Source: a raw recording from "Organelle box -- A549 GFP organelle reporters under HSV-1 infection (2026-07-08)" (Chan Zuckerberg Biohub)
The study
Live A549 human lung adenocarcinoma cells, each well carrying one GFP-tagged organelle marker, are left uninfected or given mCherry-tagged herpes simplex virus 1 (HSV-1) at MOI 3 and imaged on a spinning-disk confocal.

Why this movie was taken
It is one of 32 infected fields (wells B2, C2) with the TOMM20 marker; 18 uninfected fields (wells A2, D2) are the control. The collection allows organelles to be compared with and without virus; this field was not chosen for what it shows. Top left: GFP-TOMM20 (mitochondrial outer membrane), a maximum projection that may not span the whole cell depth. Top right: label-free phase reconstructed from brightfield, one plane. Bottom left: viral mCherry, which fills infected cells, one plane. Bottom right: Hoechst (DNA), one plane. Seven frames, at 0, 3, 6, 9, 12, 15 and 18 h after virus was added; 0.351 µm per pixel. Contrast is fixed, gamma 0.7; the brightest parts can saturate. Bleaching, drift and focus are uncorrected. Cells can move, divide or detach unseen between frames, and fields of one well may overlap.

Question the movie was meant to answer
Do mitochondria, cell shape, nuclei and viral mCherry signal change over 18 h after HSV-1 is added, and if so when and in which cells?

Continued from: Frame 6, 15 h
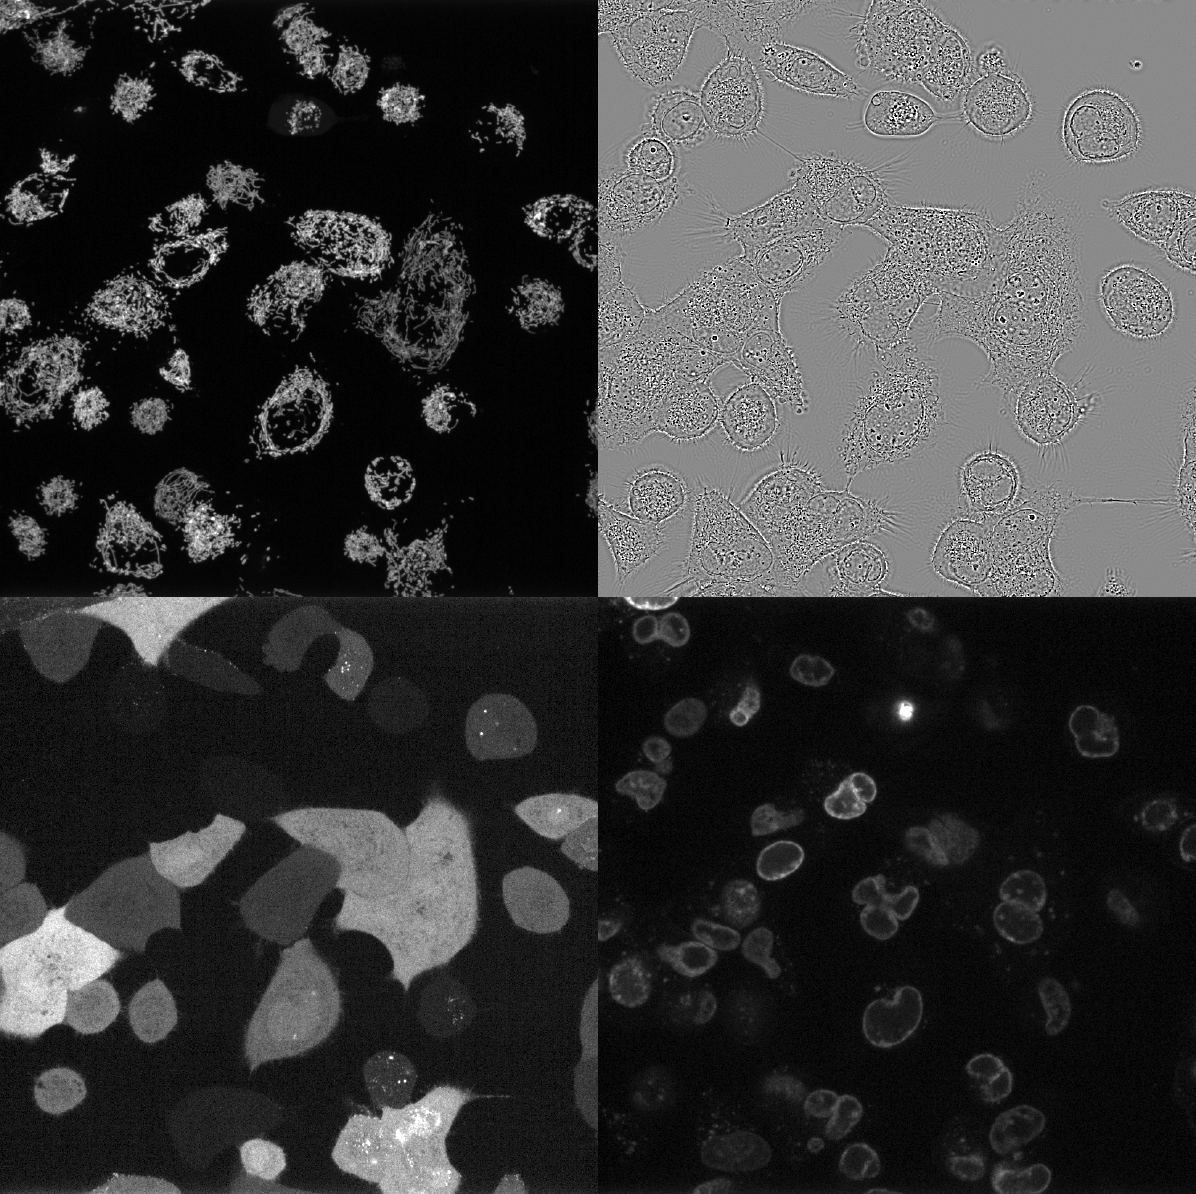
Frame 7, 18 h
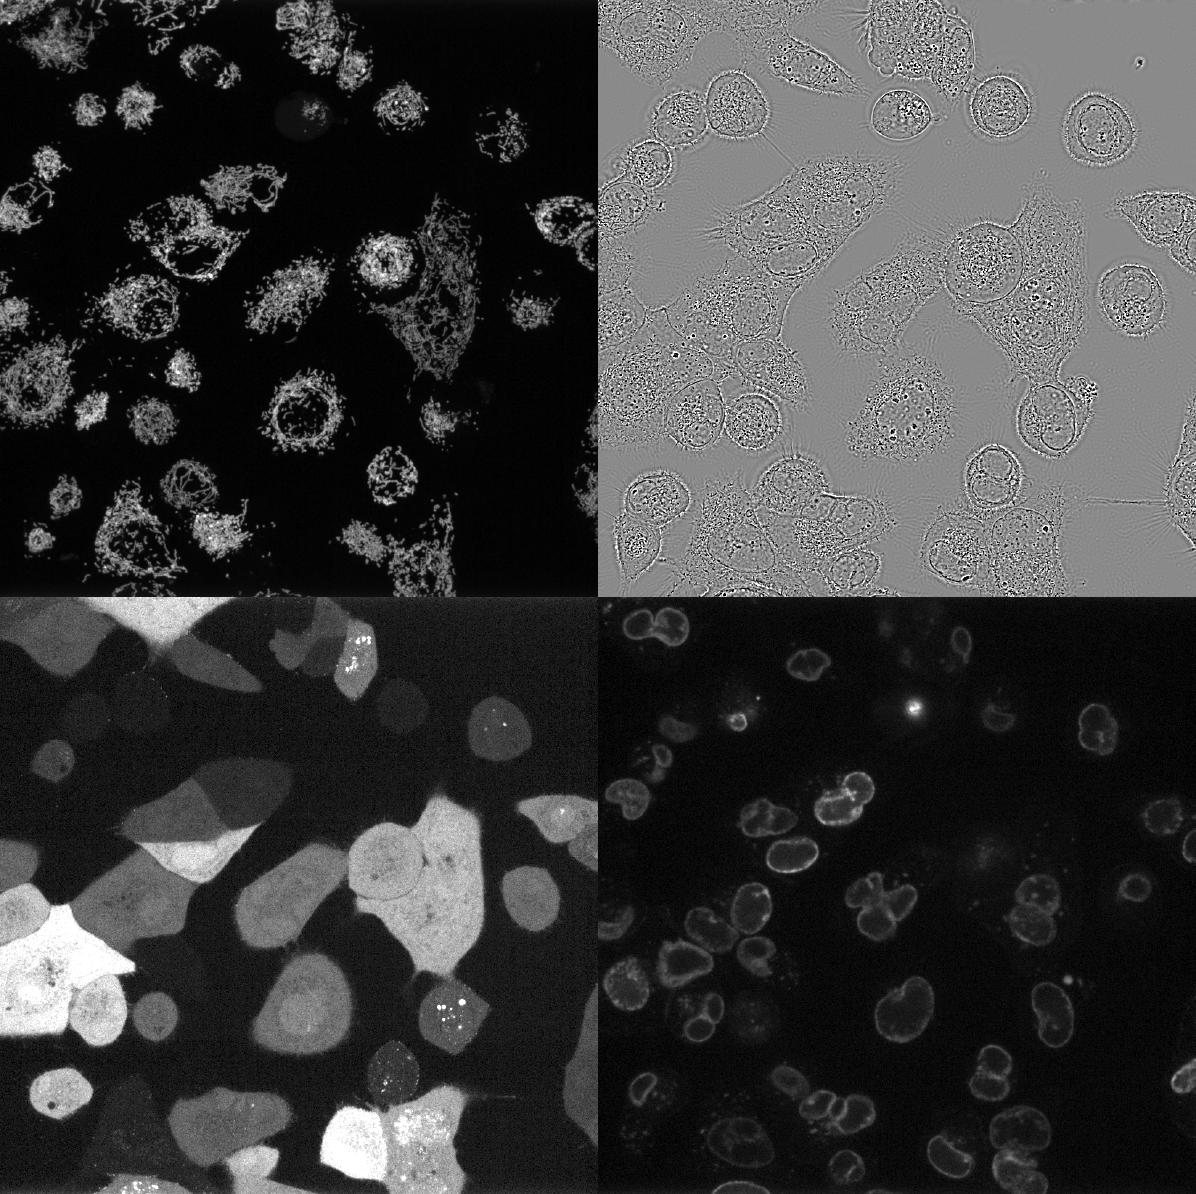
Viral expression now reaches nearly every cell: faint starters between the early expressers brighten and previously undetectable cells turn positive, still without separating late first infections from spread. The binucleate cell keeps gaining, by about a third or more, whereas the first expresser has held level since 12 h, so cells reach different plateaus. In several cells the nucleus now outshines the cytoplasm, suggesting nuclear retention of the reporter, while puncta enlarge in two others, perhaps as protein aggregates or vesicles.

The binucleate cell's bright spread neighbour has rounded, packing its mitochondria into a dense basket; its nucleus is nearly lost from the Hoechst plane, probably lifted by rounding. Another positive cell loses its pointed tail and gathers shorter mitochondria around its rimmed nucleus. Even the binucleate cell's filaments now look shorter and patchier, so mitochondrial remodelling may lag expression by hours.

Rimmed nuclei are now the norm, the most consistent change alongside mCherry; one living cell without clear mCherry keeps a textured nucleus and long threads. The dying cell rounds yet remains mCherry-negative. Uninfected fields at this time stay spread with textured nuclei, so the widespread retraction and rims go with virus, but their mitochondria also include many short pieces, so shortening alone is a weaker sign.

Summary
HSV-1 turns the host nucleus into a site for viral transcription and genome replication, and infection can alter adhesion, the cytoskeleton and mitochondria. Here cells began without detectable mCherry, with varied mitochondria and textured nuclei. Reporter remained undetectable at 3 h, while some mitochondria formed clearer threads. By 6 h one retracted cell clearly expressed mCherry and a second was barely positive, but negative cells had also retracted and mitochondria had curled into baskets. Expression then started out of step: about thirteen cells by 9 h, nearly thirty by 12 h, thirty-five by 15 h and nearly all by 18 h. Late first infections and spread cannot be separated.

Nuclei lost central Hoechst texture and gained bright rims, tentatively at 6 h in the first expresser and clearly from 9 h, probably because replication compartments pushed chromatin outward, as in Vero cells (PMC6832731); rims were common by 15–18 h. Many mitochondria became shorter or clumped at 12–18 h, yet the binucleate cell kept long filaments until its network became patchier at 18 h.

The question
The movie, read beside four uninfected fields, answers most of it. Viral expression rises from 6 to 18 h, at different times in different cells. Nuclear change is clear at 9–18 h and accompanies expression best, sometimes preceding clear mCherry; by 18 h over half of scored nuclei are rimmed, against at most a few per cent without virus. Cells retract from 6 h: the area they cover falls from about 86% to 68%, while uninfected fields fill to 95% or more. Rounding still includes negative cells and a mitotic one, and some strong expressers stay spread. Mitochondria change in two phases, threads and baskets at 3–9 h, then shorter pieces at 12–18 h, without tracking mCherry closely. Early threads also appear without virus. By a coarse measure, isolated short pieces become unusually scarce at 6–9 h, then return only to the uninfected level by 18 h, so field-wide fragmentation beyond normal is not shown. Other work reports elongation at 8–12 h (PMC11045090) and fragmentation in human cells (PMC8609356). Controls tie retraction and rims to infection but do not identify the mechanism.

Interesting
1. Nuclear rims can precede strong reporter signal: at 9 h one nucleus has hollowed with mCherry at the detection limit, and at 15 h a lobed nucleus is sharply rimmed at about 4% of the binucleate cell's signal. The reporter may mature or accumulate after replication begins. Fairly sure; image every 15 minutes with a live ICP8 replication-compartment marker, with and without a viral polymerase inhibitor.

2. The binucleate cell's two nuclei gain rims within the same interval, by 9 h, while separate neighbours differ by hours. Shared cytoplasm may synchronise infection through common viral proteins or incoming dose. This is one cell, so confidence is low; compare many binucleate cells with neighbouring mononucleate pairs, counting genomes per nucleus.

3. Some weakly expressing cells, and one strong one, carry bright mCherry puncta, seen at 9 h and prominent from 12 h; uninfected fields show almost none. They could be aggregates, viral assemblies or debris from infected cells held in lysosomes, where mCherry resists degradation. The puncta are clear, their identity is not; co-image lysosomes and capsids, and add mCherry-containing debris to uninfected cells.

